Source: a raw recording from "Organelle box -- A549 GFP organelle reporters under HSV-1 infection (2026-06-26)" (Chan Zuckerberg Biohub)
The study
Live A549 human lung adenocarcinoma cells, each well carrying one of six GFP-tagged organelle markers, are left uninfected or infected with mCherry-tagged herpes simplex virus 1 (HSV-1) at MOI 3 and imaged on a spinning-disk confocal.

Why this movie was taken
It is one of 32 infected fields (wells B4, C4) with the ACTB marker; 9 uninfected fields (well A4) are the controls. It was not chosen for what it shows. Four panels show one field: top left, GFP-tagged ACTB (actin cytoskeleton); top right, label-free phase, reconstructed from brightfield, one plane; bottom left, the virus's mCherry, which fills infected cells, one plane; bottom right, Hoechst (DNA), one plane. There are only 7 frames, at 0, 3, 6, 9, 12, 15 and 18 h after virus was added; 0.352 µm per pixel. GFP is a maximum projection that may not span the cells' depth. Fluorescence is shown with gamma 0.7 and fixed contrast; bright parts can saturate. Bleaching, drift and focus are uncorrected. Cells can move, divide or detach unseen between frames, and fields of one well may overlap.

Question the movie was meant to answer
Do GFP-actin, cell shape, nuclear DNA and viral mCherry change over 18 h after virus is added, and if so, when and in which cells?

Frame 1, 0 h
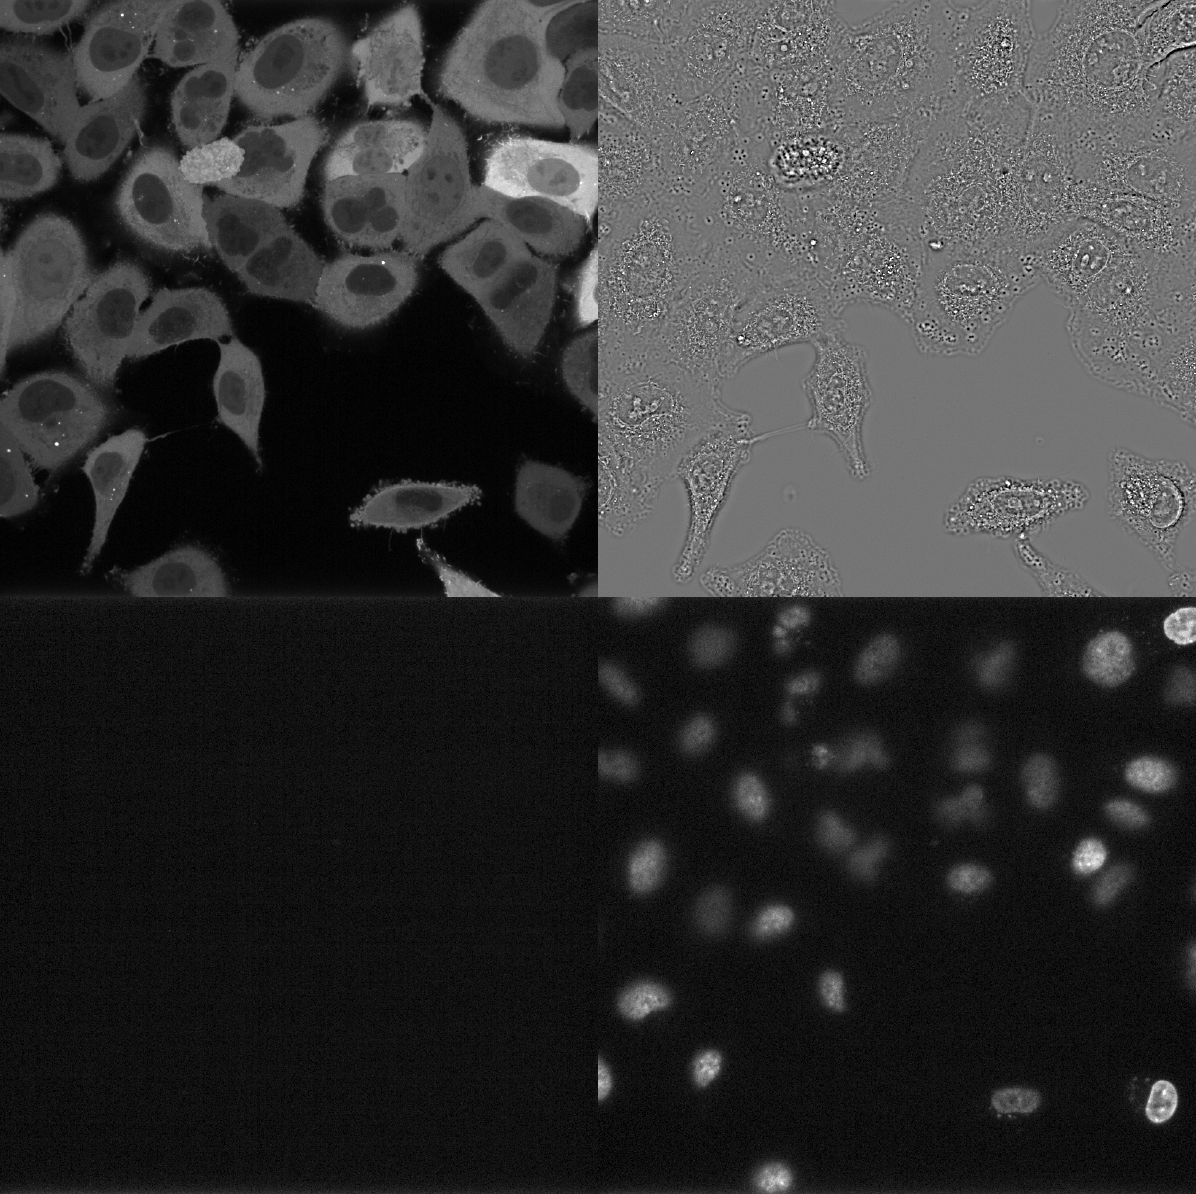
These A549 cells, a lung epithelial tumour line, hold their shape through actin: a cortex beneath the membrane, protrusions at free edges, and anchorage to substrate and neighbours, all exchanging with a soluble monomer pool. GFP-ACTB reports both pools. In other work, HSV-1 fuses with the cell, its capsid travels along microtubules to the nucleus, and viral DNA replicates there, displacing host chromatin while the cytoskeleton is remodelled and cells round up. At MOI 3, about 95% of cells should receive virus if infection is random, so the experiment asks when each one shows mCherry and whether actin, shape and DNA change with it.

No cell yet makes detectable mCherry, as expected before viral gene expression. Most cells are spread in a patchy sheet beside open substrate. Their GFP-ACTB is mostly diffuse in the cytoplasm and about half as bright over nuclei, with fine spiky or beaded protrusions at some edges and few evident stress fibres; expression varies between cells. Two cells at the gap share a thin tether, possibly left from division or a retracted contact.

Some irregularities precede any viral effect: several nuclei are lobed or fragmented, and one compact, granular, GFP-rich cell has a faint, speckled Hoechst signal. It could be rounded and loosely attached, dividing or dying; one frame cannot tell. These must not later be credited to HSV-1.

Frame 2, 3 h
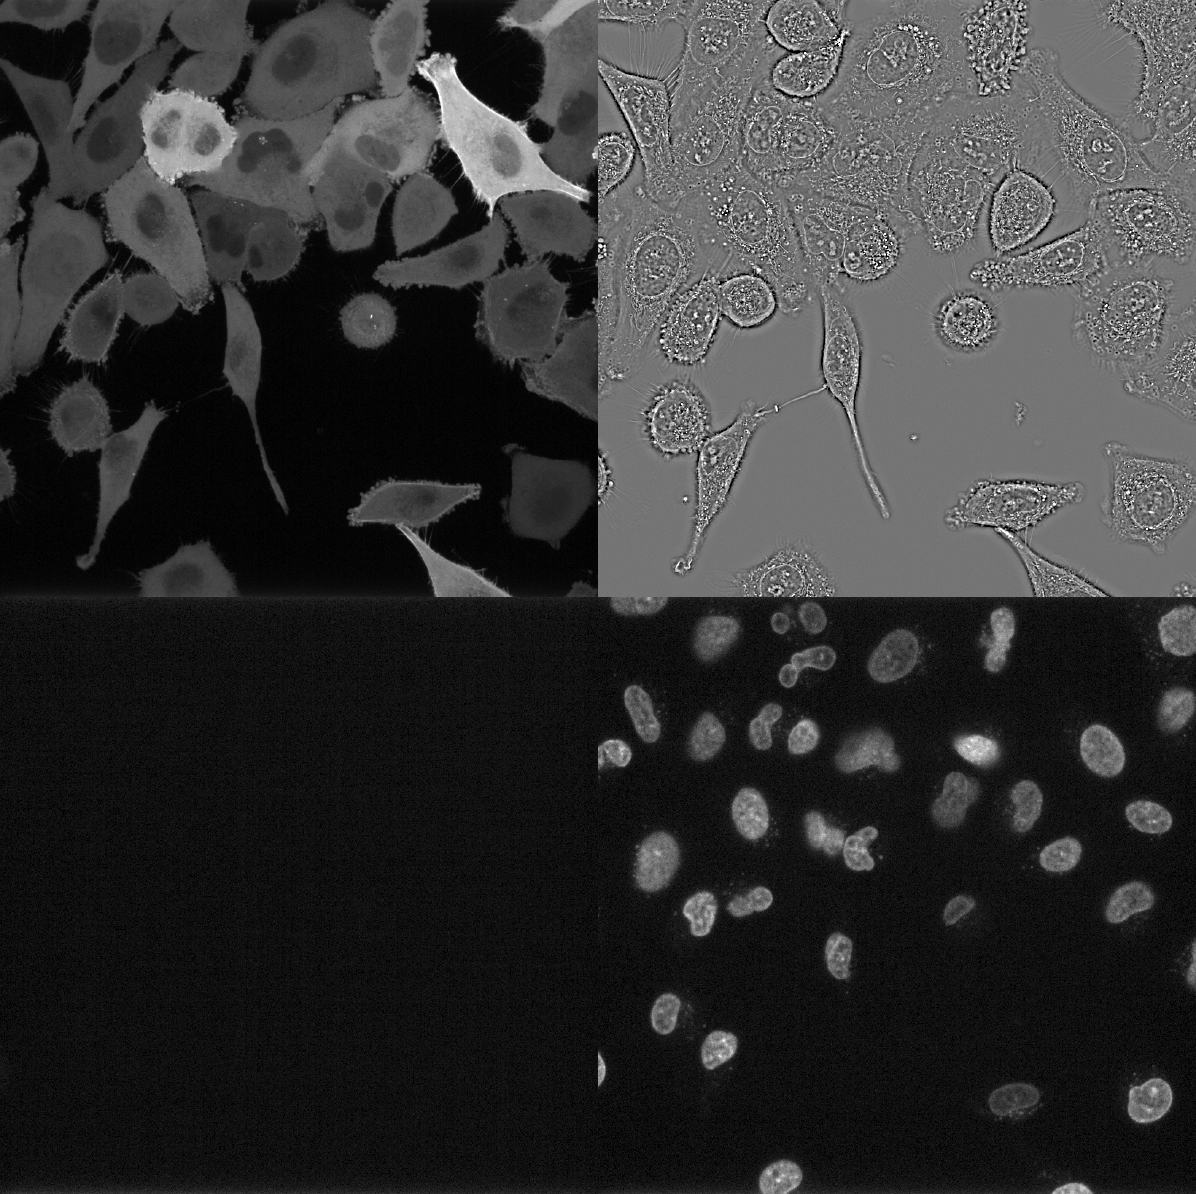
The sheet is starting to come apart as cells pull in their edges, although none makes detectable mCherry yet. Gaps have opened between former neighbours, and the area covered by cells falls from about 66% to 59% of the field. A cell beside the gap has probably become the isolated ball carrying a bright GFP-ACTB spot, and several others are rounder, with thin fibres at their edges that are probably retraction fibres. This suggests contractile cortical actin is outpulling weakened adhesions. The response is uneven: isolated cells further out keep their shape, while one tethered cell draws out a long process and keeps its tether.

Three uninfected fields do the opposite over the same interval, staying flat and covering more substrate, so ordinary motility or handling common to all wells is an unlikely cause. Virus entry, early gene products or something in the inoculum could loosen adhesion before mCherry accumulates. In fibroblasts the virion's host shutoff protein begins destroying host mRNA soon after entry (PMC7925104).

Nuclei look crisper, but thicker cells or a better focal plane could explain that, so no DNA change is shown. A bright cell with two nuclei now occupies the granular cell's place; if it is the same cell, it had been dividing or temporarily rounded rather than dying.

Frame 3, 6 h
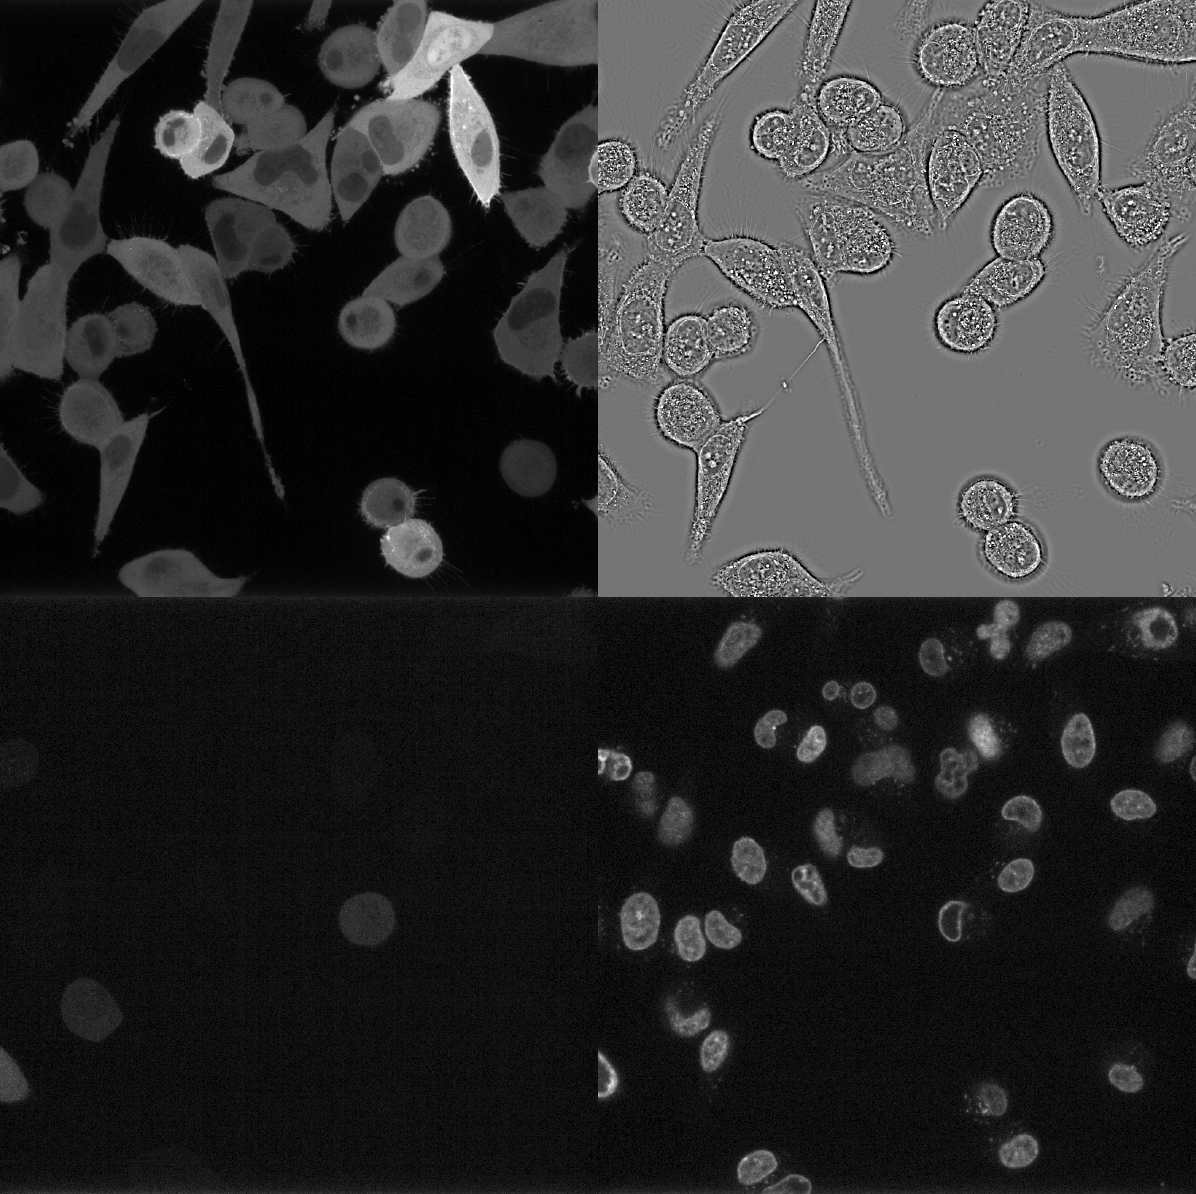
The first cells are now expressing viral genes: weak mCherry fills a ball in the gap, a rounded cell left of it and a still-elongated cell at the left edge, with a few fainter candidates. In these three, Hoechst forms crescents or rims around a dim interior, as expected if viral replication compartments push host chromatin outward. Some cells without clear mCherry have similar nuclei, so the reporter probably lags behind nuclear change, though a single focal plane can mislead.

Rounding has spread faster than mCherry, and this is the sheet's main collapse: the area covered by cells drops from about 59% to 43% of the field in three hours. The lower pair has collapsed into balls trailing retraction fibres, and the flat cell to the right is now a smooth sphere. Rounding therefore neither requires detectable mCherry nor always accompanies it. Uninfected sheets kept spreading over these hours, so the collapse goes with infection even where the reporter is still silent. The long process lengthens because its tip stays anchored while the body retreats.

The bright binucleate cell now appears as two abutting cells, as expected if it was finishing division, though two touching cells would look similar.

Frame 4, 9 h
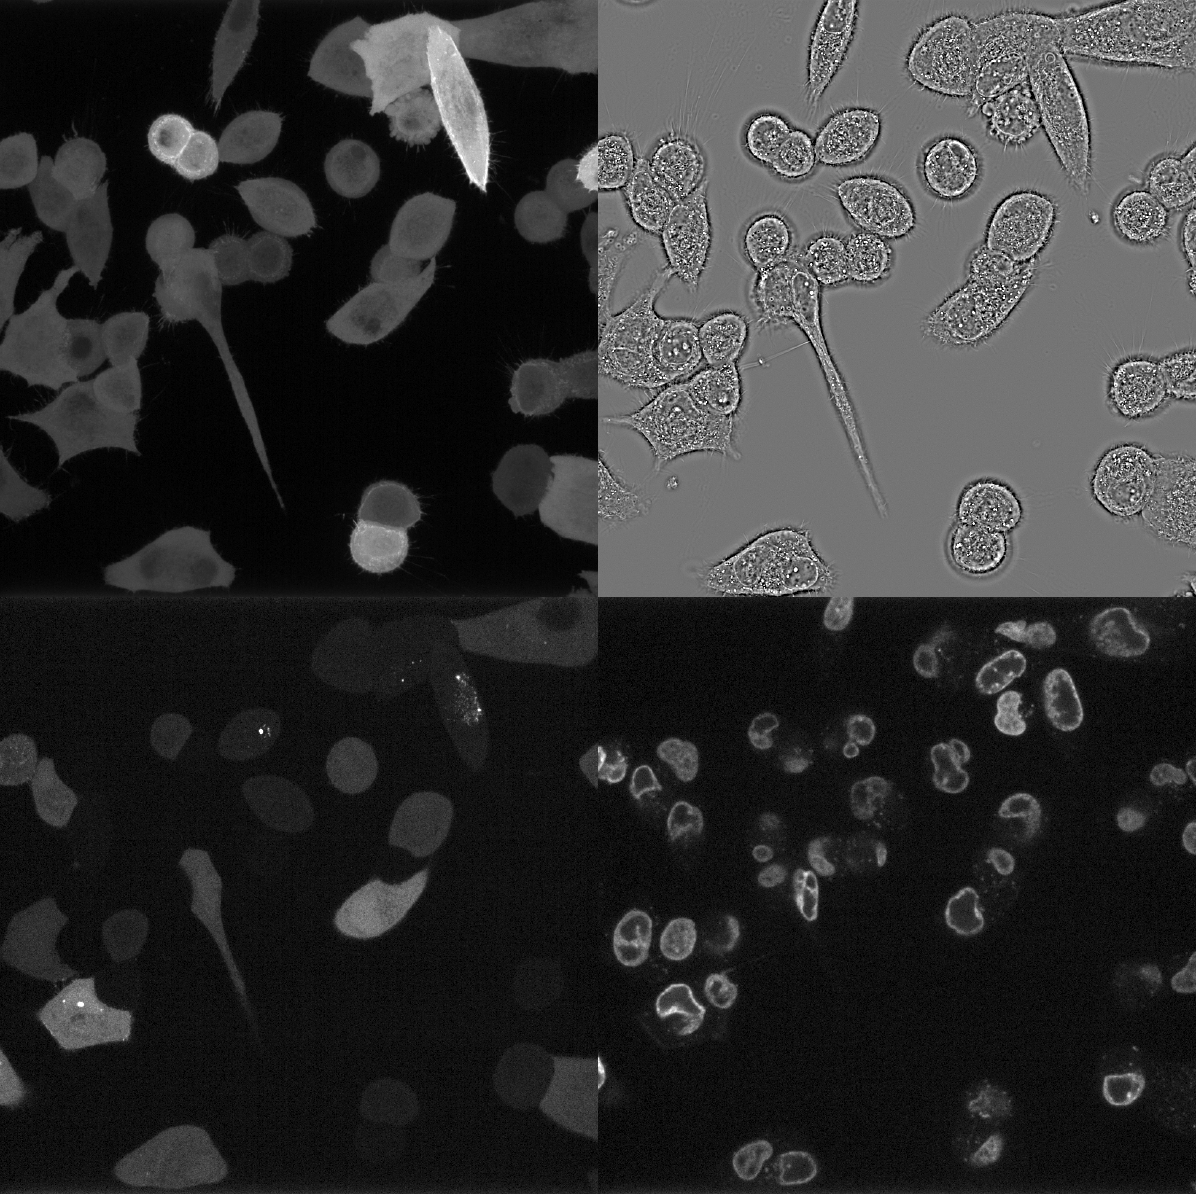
Viral gene expression has taken hold across the field: about two thirds of cells now contain mCherry, at very different levels, so infections are probably running on staggered schedules. The reporter fills the cell bearing the long process right into its shaft, but spares its clustered neighbours. Hoechst-stained chromatin forms rims, crescents or bands around dim interiors in many more nuclei, consistent with expanding viral replication compartments.

Shape does not follow mCherry simply. Two balls that were first to express it have apparently re-spread into flat cells, now the two brightest, and in both mCherry is already somewhat stronger over the nucleus. Adhesion can therefore recover during infection, even while their neighbours round. Elsewhere the upper sheet has broken into spheres and lens-shaped cells.

The nuclear gap in GFP-ACTB has faded in most cells: the typical nucleus, about half as bright as the surrounding cytoplasm at 0 h, now matches it. Actin could be entering nuclei, but rounded, thicker cells projected together would look similar. A few cells also carry bright mCherry puncta, possibly reporter aggregates or vesicular material.

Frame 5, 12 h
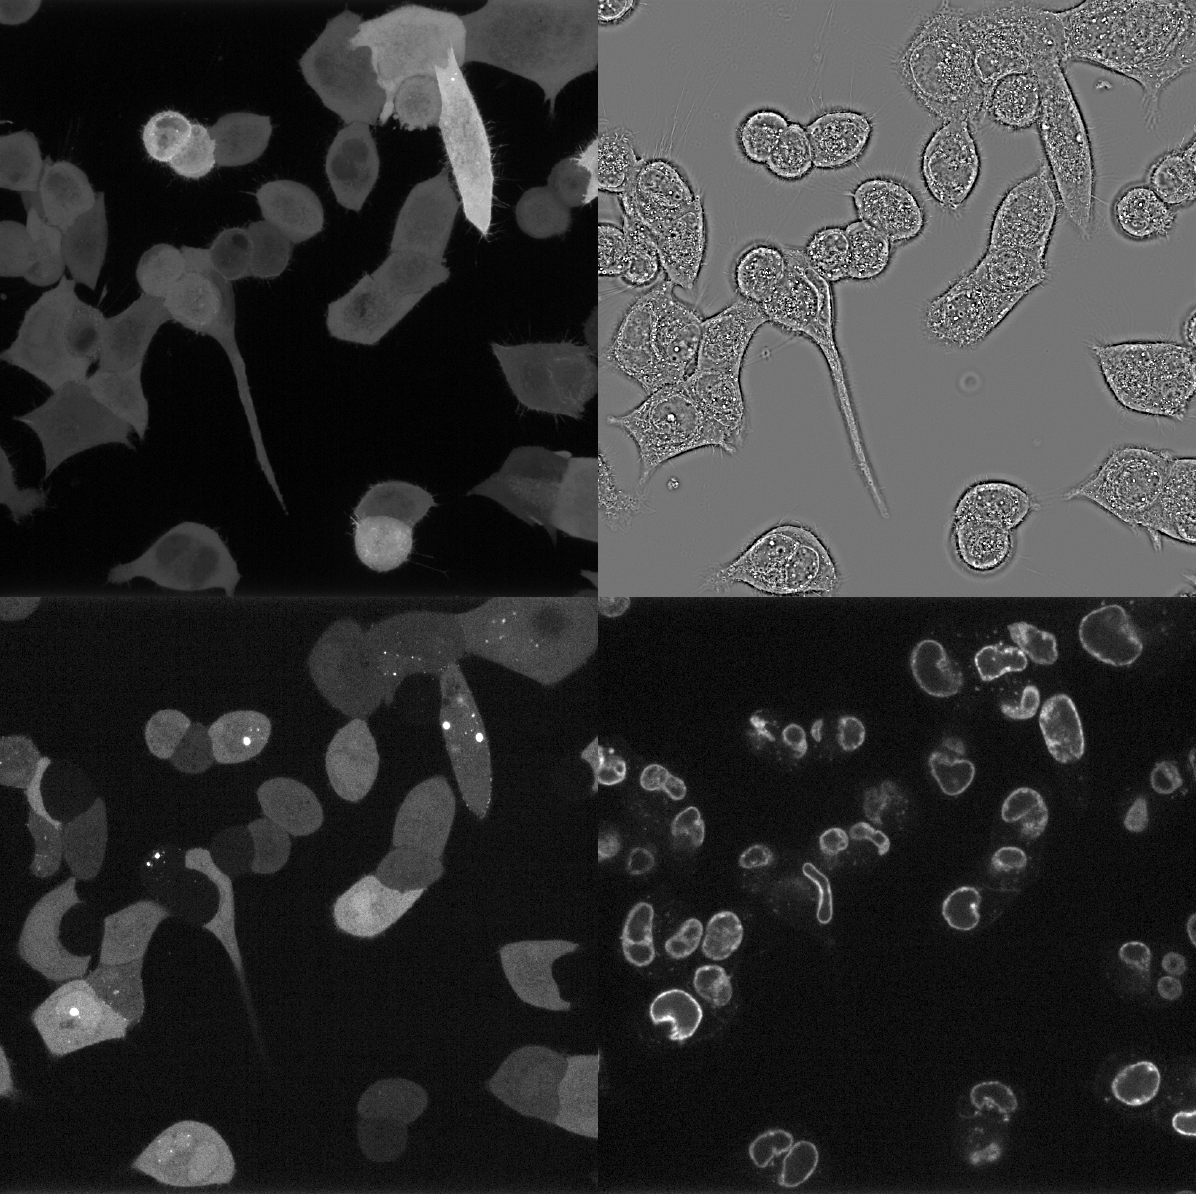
Infection is now nearly field-wide: most cells carry mCherry and many early expressers have brightened, though a few stay dark beside strong expressers, as staggered infection predicts. The excess of mCherry over the nucleus, seen earlier in the two re-spread cells, is now also clear over both nuclei of the bottom cell, so the reporter may be entering or being retained there. More nuclei are reduced to a thin Hoechst rim around a large dim interior, consistent with viral replication compartments still enlarging and pressing chromatin to the edge. One nucleus in the isolated trio has instead broken into bright clumps, so that cell is possibly dying.

Adhesion is meanwhile recovering in places. Balls at the right have flattened into angular cells, an isolated sphere has become a lens, and neighbours have rejoined, so rounding was reversible and is not a steady march toward death. As the sphere flattens, GFP-ACTB over its nucleus falls from about equal to the cytoplasm to about two thirds of it, which favours thickness over nuclear actin entry there. In most cells, however, the nuclear gap remains faint, so entry is not excluded.

In the spindle cell, scattered mCherry puncta have given way to two large spots, probably by clustering. Puncta in an otherwise dark cell may be material taken up.

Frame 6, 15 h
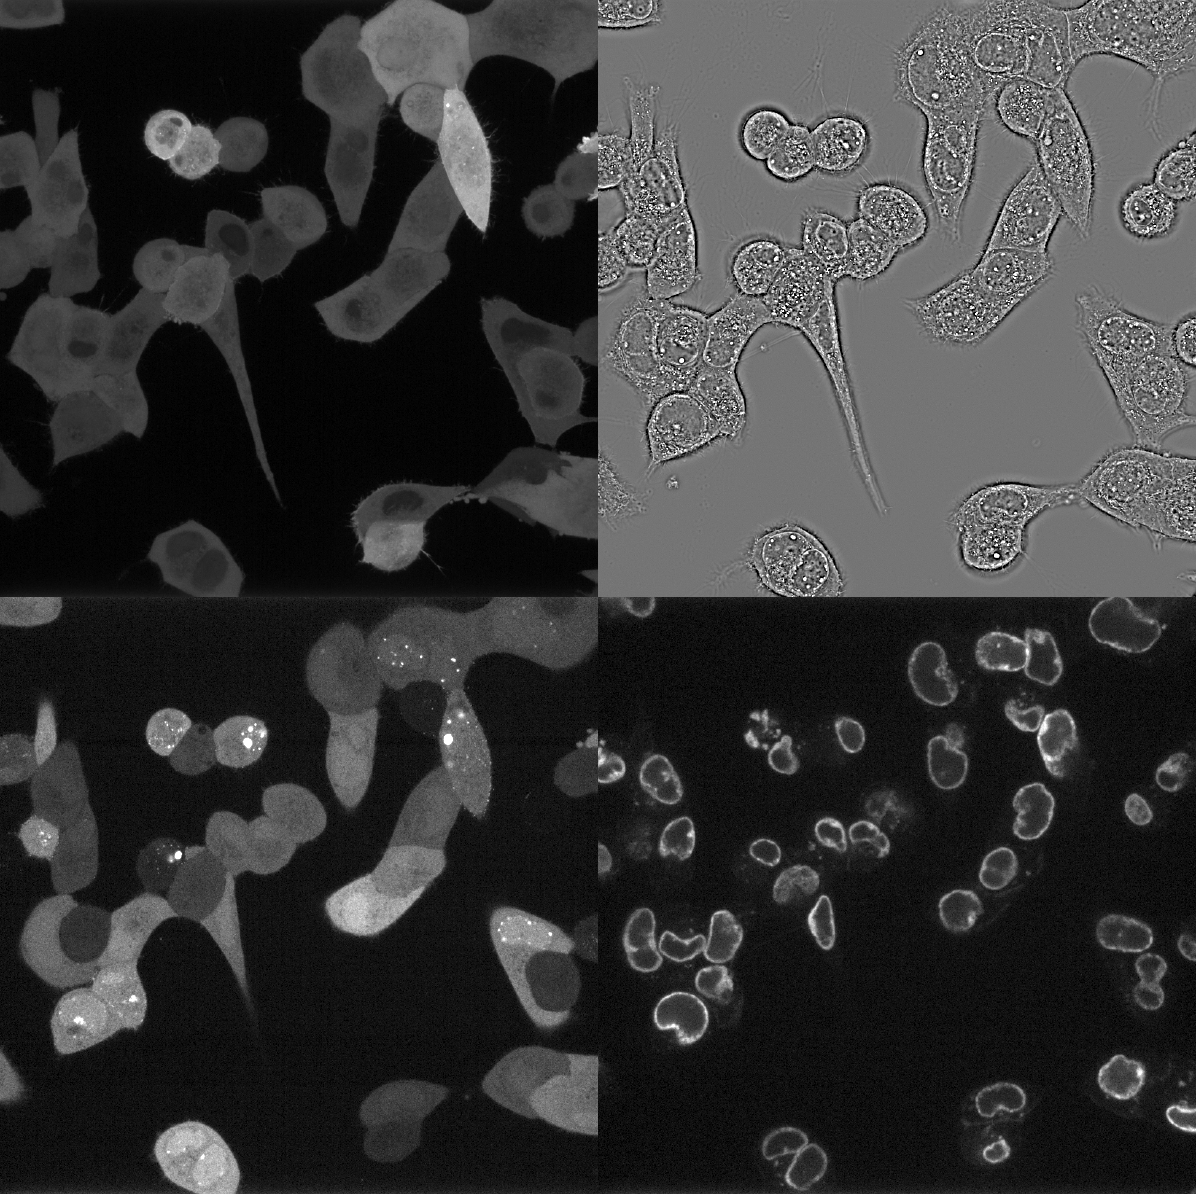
Infection is deepening inside nuclei while the last dim cells catch up. In the spread cell at the right edge, where no excess was evident before, mCherry is now clearly stronger over the Hoechst-rimmed nucleus, as it already was in the bottom cell and a lower-left cell. Several nuclei also contain mCherry puncta, including one in the upper sheet. These could be viral assembly sites if the tag is on a structural protein, or simply reporter aggregates; the tag's identity is not given, so I can't choose.

Late expressers in the central clump have brightened. The otherwise dark cell with puncta now has weak diffuse mCherry too, so its own expression is more likely than the uptake I suggested.

Chromatin is marginated into clear rims in most nuclei, while the clumped nucleus in the isolated trio stays clumped. Adhesion still goes both ways: the lower pair re-spreads and reaches its neighbour, while a trio cell rounds and the bottom cell loses its tapered extension. GFP-ACTB is again dimmer over nuclei in some flattened cells, including the right-edge cell, but across the field the contrast stays much weaker than at 0 h. Average GFP-ACTB over cell-covered area is about 12% lower than at 9 h, a mild fall rather than a collapse.

